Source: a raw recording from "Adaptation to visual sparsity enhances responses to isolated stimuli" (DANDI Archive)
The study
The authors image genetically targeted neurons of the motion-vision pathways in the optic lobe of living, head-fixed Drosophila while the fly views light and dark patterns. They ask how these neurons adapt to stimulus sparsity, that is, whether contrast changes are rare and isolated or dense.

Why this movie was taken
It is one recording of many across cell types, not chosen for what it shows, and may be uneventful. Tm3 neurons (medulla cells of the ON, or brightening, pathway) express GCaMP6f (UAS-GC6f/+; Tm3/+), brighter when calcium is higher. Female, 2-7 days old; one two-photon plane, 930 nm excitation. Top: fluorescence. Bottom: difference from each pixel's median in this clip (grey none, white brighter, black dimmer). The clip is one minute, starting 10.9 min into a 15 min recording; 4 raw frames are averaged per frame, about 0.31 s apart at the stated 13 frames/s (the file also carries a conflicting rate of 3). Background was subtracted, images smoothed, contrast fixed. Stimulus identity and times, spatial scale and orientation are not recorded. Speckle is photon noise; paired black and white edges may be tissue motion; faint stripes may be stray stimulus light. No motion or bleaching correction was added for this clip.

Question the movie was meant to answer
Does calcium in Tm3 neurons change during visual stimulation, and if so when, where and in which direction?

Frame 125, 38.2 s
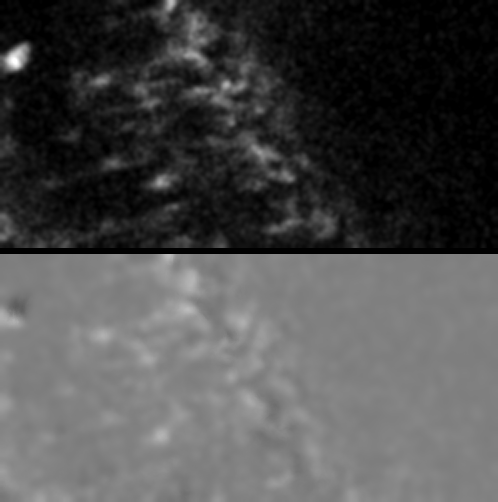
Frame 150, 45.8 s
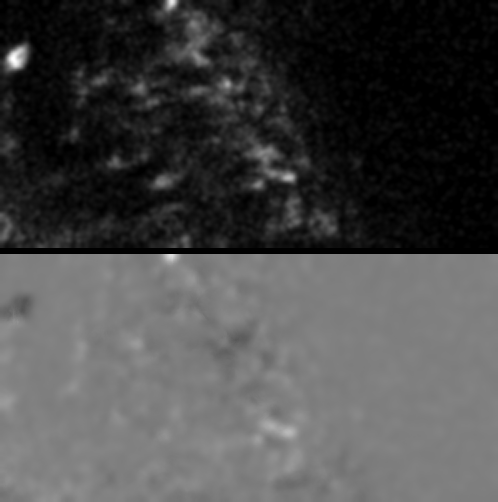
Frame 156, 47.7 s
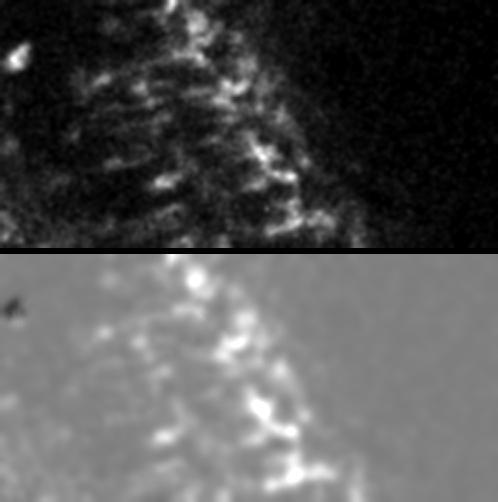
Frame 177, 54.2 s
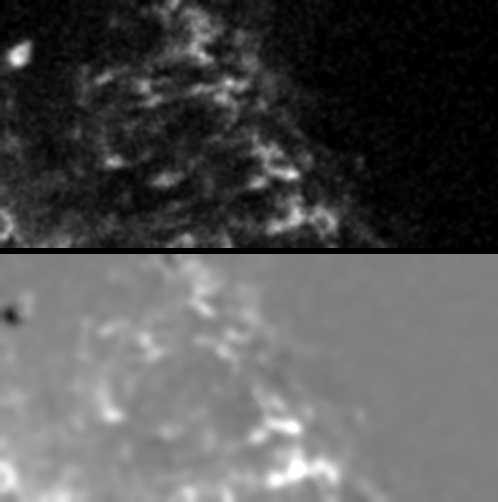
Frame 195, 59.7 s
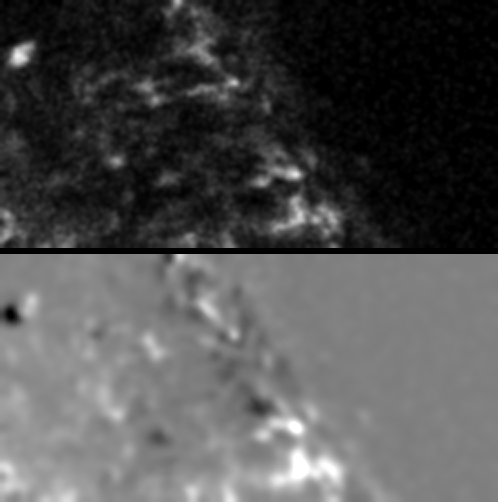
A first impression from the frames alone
The lowest columns hold a near-maximal calcium plateau for more than ten seconds. Seen: the lowest arbors rise at about 46.5 s and stay as bright as in their strongest earlier surges to the end, in the same arrangement, while earlier responses there rose and fell within about a second. The middle and upper band ebb meanwhile. Known: Tm3 ON responses are described as mainly transient, and GCaMP6f clears in well under a few seconds. Inference: sustained or fused local drive, a tonic state confined to a few columns, or impaired calcium clearance. The arbors were almost dark at the earlier floors, so a small shift in plane is a weaker explanation, but slow axial drift is not excluded.

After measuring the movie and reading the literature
Fly visual neurons stay lit and stop flickering
In one minute of imaging from one fly, vision neurons that had flickered every second became bright and nearly steady for the last 13 seconds, longest at the lower edge of the picture, but the recording cannot say whether the screen changed or the tissue stopped responding normally.

The tests that would settle the cause (the stimulus log, the remaining minutes and a z-stack) are not available. What follows separates what is seen from what is guessed.

Seen: for 46 s these Tm3 arbors rise and fall within about a second, nearly vanishing in three quiet spells, with decays of 0.5-0.8 s. At 46.5 s the lowest arbors step up and stay above 80% of their earlier range for 13.5 s, to the end of the clip; earlier, even 60% was never held longer than 1.2 s. By tiles, 17 of 26 lower and 4 of 32 upper regions hold a late run of at least 10 s; 0 of 58 did before. The observation stands, as a single event in one fly.

The first reader's idea of a few tonic columns does not. Relative fluctuation is lower than in any earlier 12 s window in 58 of 58 tiles, absolute fluctuation in 51 of 58. What is local is how long the brightness lasts: the upper band fades over 13-15 s, the lower does not.

Low columns lead, which could suggest a spreading event. That reading failed its test: in ordinary earlier responses the top of the band also follows the low arbors by one frame. At 46.5 s the middle and top rise in the same frame as the low arbors. The onset therefore looks like a visual response.

Why the flicker then stops is untested. A screen that became steady, or flickered too fast for 0.31 s frames, is my leading explanation at about 45%; a related ON cell, Mi1, holds a plateau under maintained light. A tissue state, such as the depolarization events known from stressed fly and locust nervous systems, keeps about 35%: lower arbors fail to adapt, 11 of 26 lower tiles average above all earlier peaks, and coupling to stray light disappears. That coupling test is weak, because stray light itself varied little late and split halves of the dark field disagree.

Drift is real but late: small until about 51 s, then up to 1.9 half-resolution pixels with new structure on the left. It may produce the left-hand brightening, but shift correction keeps the plateau (18 of 27 lower tiles). Axial motion is not excluded.

None of five other movies shows such a plateau, but their stimuli are unknown and four are first minutes. The source paper's text was not found. What is new is one unexplained plateau, worth checking against the log near 11.7 min, not a mechanism.

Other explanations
1. Tissue state: lasting depolarisation, impaired calcium clearance or injury (about 35%). For: 58 of 58 tiles lose modulation; decay slows from 0.5-0.8 to 13-15 s; low arbors followed the stray-light proxy by one frame at 24-46 s (r=0.54) and not at 48-60 s (r=0.07). Against: the onset order is the ordinary response order; a shared bump remains at 49.2-49.5 s; the lost coupling is uninformative if light stopped varying; split halves of the dark field do not agree, so the proxy is weak.

2. Tissue movement as the main cause (about 15%). For: late drift, shrinking reference blob, left-side energy unexplained by earlier images up from 4% to 24%. Against: at 46.5-51 s low-region pattern correlation is 0.95, mean shifts are below 1 px, and shift correction keeps the result (18 of 27 lower tiles). No z-stack, so axial motion is not excluded.

3. Tonic drive to just a few columns, the first reader's local reading (about 3%): contradicted by modulation loss in 58 of 58 tiles.

4. Saturation, bleaching or frozen file frames (about 2%): low arbors unsaturated, signal rises, image keeps moving.

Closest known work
Nearest for the leading reading: PMC13211874 (opened, passages). Mi1, C2 and C3 calcium shows a transient, then a sustained plateau during maintained light. Same: plateau in the ON pathway. Differs: known stimulus and other cells; the passages gave no Tm3 kinetics.

Nearest for the tissue rival: PMC3236231 (opened, passages). Fly brain under ouabain: potassium surges and a final plateau. Differs: electrode, imposed stress, no calcium imaging; propagation not measurable.

PMC5579280 (opened, passages): locust chill-induced spreading depolarization, with a visual neuron failing. Differs: species, cold, electrophysiology.

PMC8371135 and PMC7485980 (opened, passages): no matching Tm3 plateau in the passages returned. PMC10683553 (not opened).

Left as new: only this one unexplained 13.5 s Tm3 plateau with loss of modulation; no new mechanism.

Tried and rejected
Spread of the rise across the field: suggested by onset maps, rejected because earlier responses have the same low-before-top lag; my first draft had counted it as support for a tissue state. Confinement to a few columns: rejected (58 of 58 tiles). 'Two- to nine-fold' loss as a general figure: true of five band regions, but tile medians are 0.42 relative and 0.51 absolute, and 8-px blocks, which carry more noise, give 0.55. Saturation in low arbors: rejected; the reference blob does saturate. Rigid shift: rejected for onset; the first registration attempt failed on a software argument. Stray light as a stimulus log: too weak.

Could the processing have made it? Averaging four frames hides flicker faster than about 1.6 Hz (inference), so a switch to fast flicker could look like a plateau. The same averaging applied before 46 s, so it cannot alone cause the change. Fixed contrast was inverted; the median panel was not used for measurement. The excerpt ends during the plateau, so 13.5 s is a lower limit. The conflicting rate of 3 would lengthen all times about fourfold.

